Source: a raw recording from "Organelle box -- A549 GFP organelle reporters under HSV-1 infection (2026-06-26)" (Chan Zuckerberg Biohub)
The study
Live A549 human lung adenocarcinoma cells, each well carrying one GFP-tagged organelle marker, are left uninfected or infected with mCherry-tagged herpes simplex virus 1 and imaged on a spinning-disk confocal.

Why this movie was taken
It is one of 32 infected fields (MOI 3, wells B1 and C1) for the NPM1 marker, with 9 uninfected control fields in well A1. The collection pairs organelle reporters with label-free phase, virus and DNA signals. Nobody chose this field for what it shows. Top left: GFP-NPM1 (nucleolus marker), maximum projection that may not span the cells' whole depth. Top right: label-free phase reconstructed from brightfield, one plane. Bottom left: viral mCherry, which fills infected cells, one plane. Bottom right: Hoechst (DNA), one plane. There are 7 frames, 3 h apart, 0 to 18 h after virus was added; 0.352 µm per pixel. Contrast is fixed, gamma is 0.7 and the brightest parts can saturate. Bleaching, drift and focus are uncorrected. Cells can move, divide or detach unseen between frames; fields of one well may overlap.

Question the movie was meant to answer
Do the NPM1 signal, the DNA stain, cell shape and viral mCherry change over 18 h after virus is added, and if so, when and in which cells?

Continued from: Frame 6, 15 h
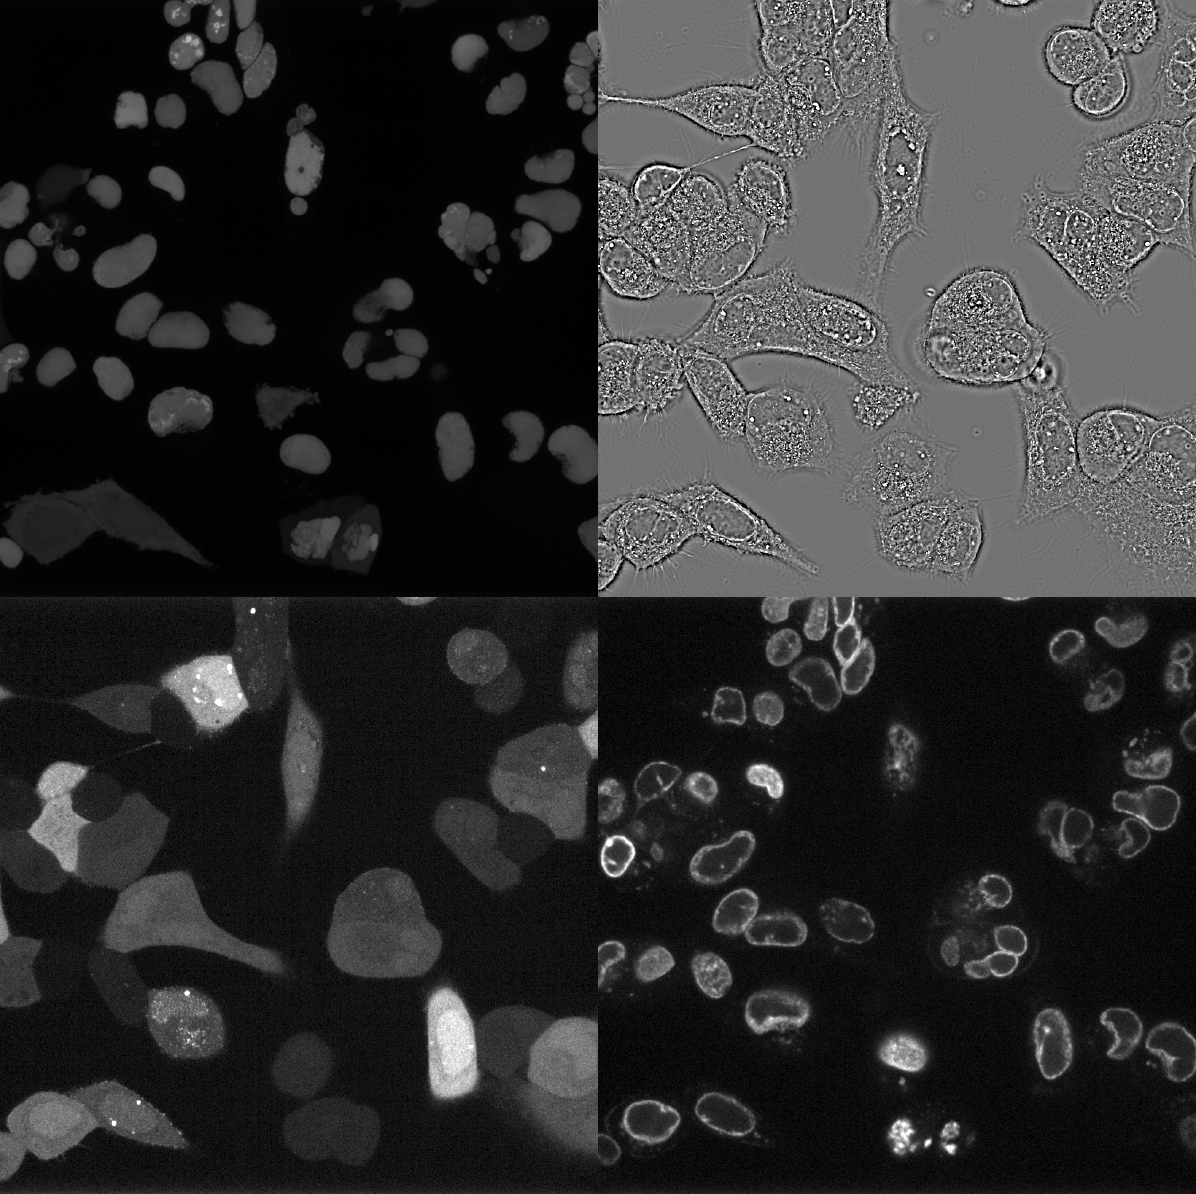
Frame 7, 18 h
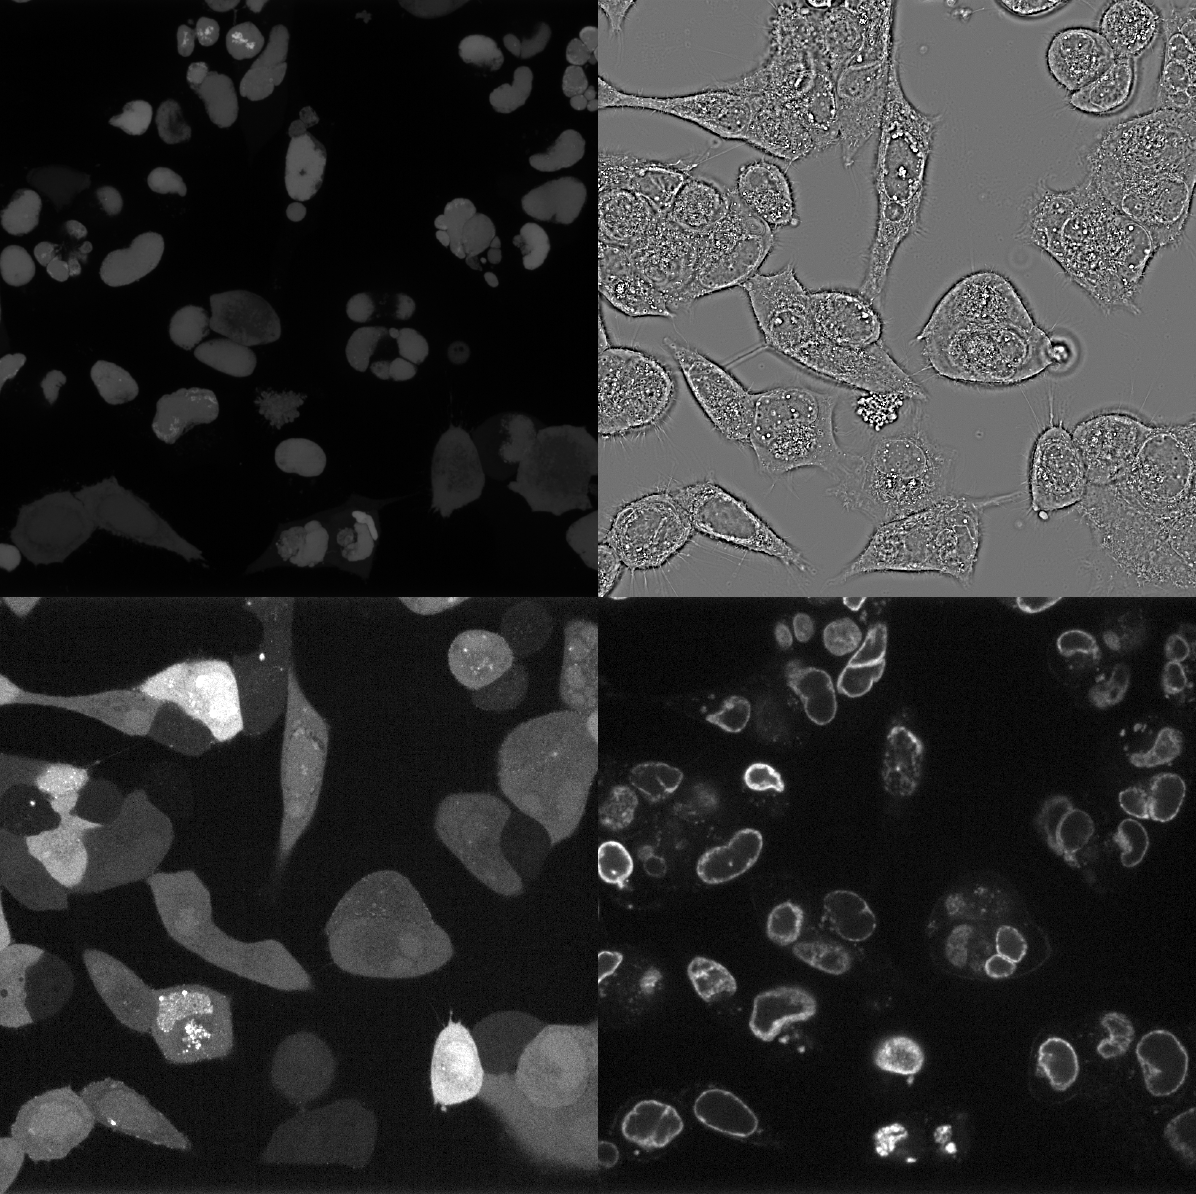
Late infection is now breaking nuclear retention in more cells. The brightest cell right of the gap, which kept NPM1 nuclear at 15 h, now has NPM1 throughout a contracted body with trailing fibres. The large cell at the right edge has leaked too, and the weakly mCherry-positive cell between them has partly done so. A cell lying on the elongated one left of centre has also leaked NPM1 into its cytoplasm around a hollow, rimmed nucleus, yet its mCherry has stayed at background throughout. It is probably infected without visible reporter, so lack of mCherry cannot exclude infection. Chromatin rims persist in all four, favouring a leaky envelope or lost NPM1 retention over nuclear disintegration. The brightest upper-left cell keeps NPM1 nuclear, so reporter level still does not predict timing.

In the curved-nucleus cell, mCherry grains have intensified over the nucleus and in a cluster within its concavity. That placement fits viral products accumulating at nuclear and juxtanuclear assembly sites, though aggregates remain possible.

In the central cluster, a smaller mCherry step still separates the upper cell from an even lower body holding several nuclei, so any fusion is confined to the lower cells. The abnormally divided pair has spread into what now looks like one body: the seam is no longer visible and cytoplasmic NPM1 is even around two clumped nuclei, so cytokinesis probably failed. Most infected cells remain attached at 18 h.

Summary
HSV-1 turns the nucleus into a viral DNA factory, and these cells show the consequences asynchronously. At 0–3 h no cell expressed detectable mCherry, although nucleoli already ranged from bright and irregular to faint and NPM1 contrast had begun to fall by 3 h. At 6 h a few cells became faintly positive, and some nuclei had chromatin rims around hollow interiors. From 9 to 12 h mCherry rose and appeared in more cells, and NPM1 left nucleoli for the nucleoplasm. Growing replication compartments would explain the chromatin rims and may help disperse NPM1, though they were not labelled; in other work the viral protein UL24 is enough to move NPM1 (PMC3019417). By 15 h NPM1 was nearly smooth in most nuclei and rimmed chromatin was widespread. A later step began in one cell at 12 h, its partner and a left-cluster cell followed by 15 h, and the bright right-of-gap cell and others by 18 h: NPM1 filled the cytoplasm while chromatin rims persisted, probably through lost nuclear retention. Cells retracted, and some rounded, from 6 h, including mCherry-negative ones. Most infected cells were still attached at 18 h.

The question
Yes, all four change. Viral mCherry is first detectable at 6 h, is clear over about 13 of 40 nuclei at 9 h and is strongest at 18 h. Nuclei with NPM1 patches fall from about 73% at 0 h to 63% at 6 h and 22% at 15 h, mostly between 6 and 15 h; nuclear retention then fails in some cells from 12 h. Chromatin margination is clear in a few cells at 6 h and in about half of nuclei by 9 h. Retraction is visible by 6 h. In three uninfected fields there was no mCherry, at least 94% of nuclei in two fields and 85% in the third kept nucleoli at every time, and cells spread to close their gaps, so nuclear change and retraction belong to the infected condition. Within the field, nuclear changes are commonest in mCherry-positive cells, but some nuclei were smooth or rimmed before mCherry was seen, and one cell went through every step without it. Starting differences, focus, bleaching, uncertain tracking and a single control well limit causal claims.

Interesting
1. NPM1 escapes the nucleus while chromatin rims persist, and mCherry level does not predict when: the brightest upper-left cell retains it at 18 h, whereas a cell with no detectable mCherry has lost it. This could reflect a leaky envelope, since other work reports impaired nuclear pores in HSV-1 infection (PMC6584977), or altered NPM1 retention. The escape is clear and its cause uncertain. Imaging lamin together with an inert nuclear reporter every few minutes would separate these.

2. The once-blebbed cell recovers and spreads, so its blebbing was not terminal. Its chromatin lines a darker interior at 12 h, looks filled at 15 h and is rimmed again at 18 h, while NPM1 becomes smooth and mCherry rises weakly. Slow or late infection is likely, with the 15 h view perhaps a matter of focal plane. My confidence is moderate, from one cell. Staining ICP4, ICP8 and viral DNA would test it.

3. A rounded cell with clumped DNA at 9 h looks like two adjoining cells at 15 h, but by 18 h no seam is visible and two clumped nuclei share one spread body. Abnormal mitotic exit with failed cytokinesis, perhaps disturbed by infection, is likely, but infection's role is a guess. Frequent histone and tubulin imaging in infected and uninfected wells would test it.

